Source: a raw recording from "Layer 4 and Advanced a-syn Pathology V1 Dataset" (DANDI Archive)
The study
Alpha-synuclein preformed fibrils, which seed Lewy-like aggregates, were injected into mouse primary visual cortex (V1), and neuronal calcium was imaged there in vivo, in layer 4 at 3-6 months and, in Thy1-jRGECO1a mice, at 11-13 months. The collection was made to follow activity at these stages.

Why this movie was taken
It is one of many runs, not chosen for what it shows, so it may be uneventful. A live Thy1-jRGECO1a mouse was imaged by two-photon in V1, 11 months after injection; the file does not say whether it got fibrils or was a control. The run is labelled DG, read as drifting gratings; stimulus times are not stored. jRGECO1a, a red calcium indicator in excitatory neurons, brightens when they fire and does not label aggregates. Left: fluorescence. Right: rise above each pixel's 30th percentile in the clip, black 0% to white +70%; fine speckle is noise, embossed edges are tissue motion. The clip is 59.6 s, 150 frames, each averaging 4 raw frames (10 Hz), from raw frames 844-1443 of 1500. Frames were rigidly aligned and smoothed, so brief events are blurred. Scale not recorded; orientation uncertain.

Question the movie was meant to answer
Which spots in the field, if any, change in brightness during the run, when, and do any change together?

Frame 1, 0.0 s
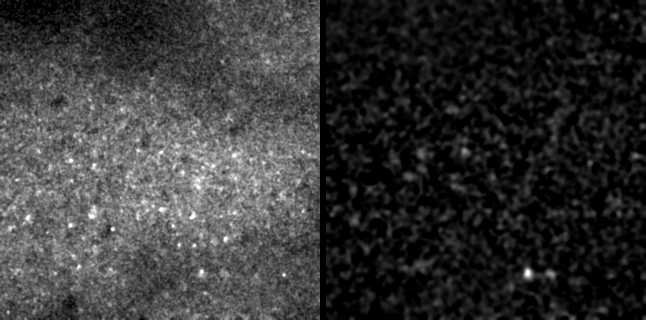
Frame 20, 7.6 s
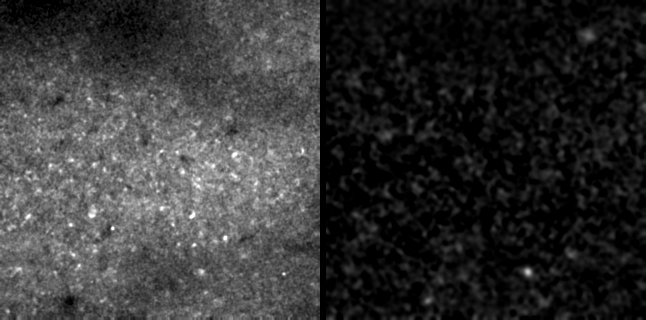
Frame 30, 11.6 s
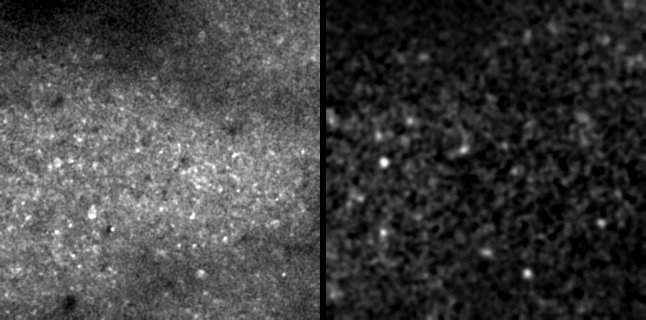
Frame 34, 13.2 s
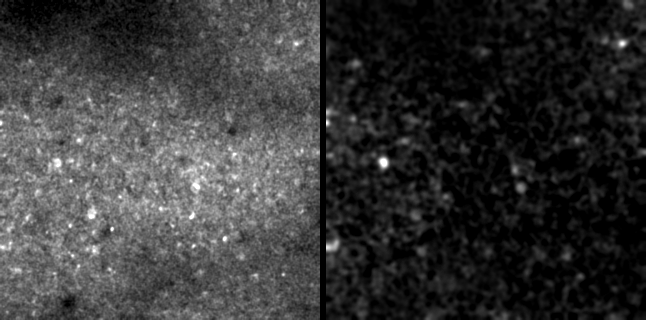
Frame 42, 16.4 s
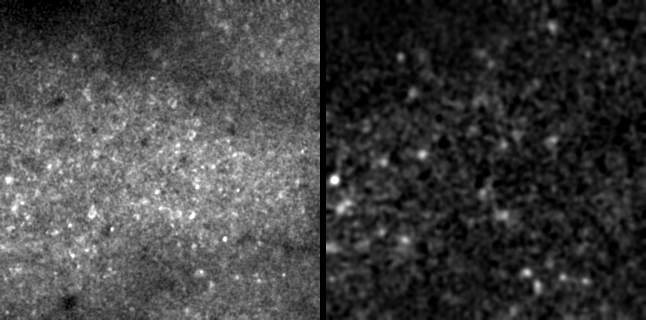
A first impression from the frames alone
The roughly 4 s lift returns to its original timing after two off-beat lifts, as an external clock would. Seen and recorded in the notes: lifts fall near 0.4, 4.4, 8.4, 12.4, 16.8, 20.4, 24.8, 28.4 and 32.4 s. Displaced lifts come at 35.2 and 37.6 s, and lifts at 40.4, 48.4 and 52.4 s are back on the first schedule. Inference: an intrinsic oscillator would probably have its phase reset by large off-beat events, whereas a repeating stimulus would not. The off-beat lifts would then be spontaneous or arousal-related activity added on top. The lift is also weak in the shadowed tissue, where additive monitor light should look proportionally largest. Strength varies from large at 12.4 s to barely visible near 56.4 s, so the cortical response to each presentation is unreliable.

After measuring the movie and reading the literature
Four-second brightening probably follows the stimulus clock
Diffuse brightness in mouse visual cortex tends to rise every 4 seconds, clearly in five of six recordings and weakly in the sixth, at similar times counted from the start of recording in four mice, so an outside timer, probably the repeating visual stimulus, most likely drives it.

What cannot be tested comes first: no stimulus times, grey-screen run, running or pupil record exists, so naming the clock as the gratings, and the off-beat lifts as arousal, is inference.

The pattern itself is there. Brightness across the tissue rises at all nine expected times from 0.4 to 32.4 s. Two lifts at 35.2 and 37.6 s fall off the beat. Afterwards lifts at 40.4, 48.4 and 52.4 s return to the old schedule, while 36.4 s is missing, 44.4 s merges into a later lift and 56.4 s is barely visible. The early rhythm predicts the later part best at zero shift (r 0.51). Yet this clip alone does not prove a clock: smooth random signals give as strong a rhythm at some period in 11% of cases, and with one bin of tolerance the late peaks are no better than chance.

The case for a clock rests on the other recordings. A 4 s component appears in all six runs, weakly in one. Its phase against the microscope's frame count clusters within about 0.7 s across four mice (p 0.001 for six runs, 0.005 with one clip per mouse). Independent brains would not share a phase with a frame counter. The match is not exact: two runs of mouse 1222 differ by 0.6 s. The first reader's conclusion is therefore likely right, but the reset argument was an assumption and did not establish it.

The reader's shadow argument was wrong: relative to baseline the lift is as large in shadow as elsewhere. Better tests favour tissue signal in this movie. Darker lumen-like pixels rise in proportion to their brightness, and an injected flat light does not behave so. Each lift has its own reproducible spatial pattern (r 0.71 within a lift, 0.08 between), unlike a lamp or laser. Against this, the periodic part looks nearer to a flat offset in three other runs (596, 612, 541), and the small lifts here are flat too, so some monitor light or out-of-focus signal may contribute.

The signal is diffuse; active spots are not significantly locked (p 0.15). This matches published grating responses in V1 neuropil, more reliable than in single cells, with ongoing activity adding variability.

Averaging and excerpting could not create the shared phase, since clips began at different frames. No source paper was found. What is left is practical: the likely 4 s stimulus cycle of these unlabelled runs. It says nothing about synuclein.

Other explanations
1. Monitor light on the detector. Also externally timed, so the phase test does not exclude it. For: comb cleanest in darkest tissue; flat-looking periodic part in 596, 612, 541. Against in main: lumen scaling, fit intercept -0.22 [-0.50, 0.02], patterned and variable lifts. Main cause in main 8%; some contribution in other runs 30%.
2. Scattered or out-of-focus neural fluorescence: explains flat but variable periodic signal in those runs; not separable from rival 1 here. It would still be stimulus-locked neural signal.
3. Intrinsic 4 s oscillator. Against: phase clustering across mice. For: a free-period test of the main clip alone does not exclude it (p 0.11). 3%.
4. Laser-power or gain cycle of the microscope. It would pass both the phase and the lumen test. Against: lift size from -1.0 to 8.4% and a different pattern each time. 4%.
5. Motion. In-plane excluded at this scale; axial motion untestable. 2%.
6. Off-beat lifts as responses to another stimulus phase (2 s harmonic seen in 541). 35.2 and 37.6 s lie at bins 7 and 3 of 10, so not one fixed offset response, but not excluded.

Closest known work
Nearest: PMC5519560 (opened): gratings in mouse V1 evoke neuropil responses stronger and more reliable than those of neighbouring cells, coherent across the field. Same: diffuse locked signal, spots not significantly locked. Differs: OGB/GCaMP6s, layer 2/3, logged stimuli, different timing (0.5-0.6 s on, 1.5 s off), no fibrils. Left as new: only the recovered 4.0 s cycle of these unlabelled runs.
PMC6510533 (opened): ongoing activity adds to visual responses and explains much trial-to-trial variance. Same: variable lifts and the additive idea. Differs: widefield, task.
PMC6181368 (opened): tuned grating responses in V1 of anaesthetised Thy1-jRGECO1a mice. Differs: cell bodies, no fibrils.
PMC8643497 (opened for stimulus terms only): cortical imaging after striatal synuclein seeding; no grating result in the passages returned.

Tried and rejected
Free-period surrogate test on the single clip (p 0.11) and peak-variance growth: neither proves a clock. Locking of spots: not significant (p 0.15); spots rarely repeat between presentations (Jaccard 0.00-0.04), as tuned firing or noise would give. Global additive/scaled decomposition: the parts are anticorrelated (-0.66 in main), so confounded by patchy activity; replaced by the lumen test with injected controls. Display clipping as cause of the lumen result: unchanged in never-clipped pixels (0.63 vs 0.64, 0.75 vs 0.76, 0.85 vs 0.89). Noisy-injection control overshoots slightly (flat gives 1.03-1.11), so small leaks cannot be measured. Processing: averaging 4 raw frames and 1-2-1 smoothing blur events but have no 40-frame cycle, and clips began at different raw frames (phase relative to clip start R 0.50 against 0.92 relative to raw frames), so excerpting did not create the shared phase. Smoothing can make random signals look rhythmic, which is the free-period p of 0.11.

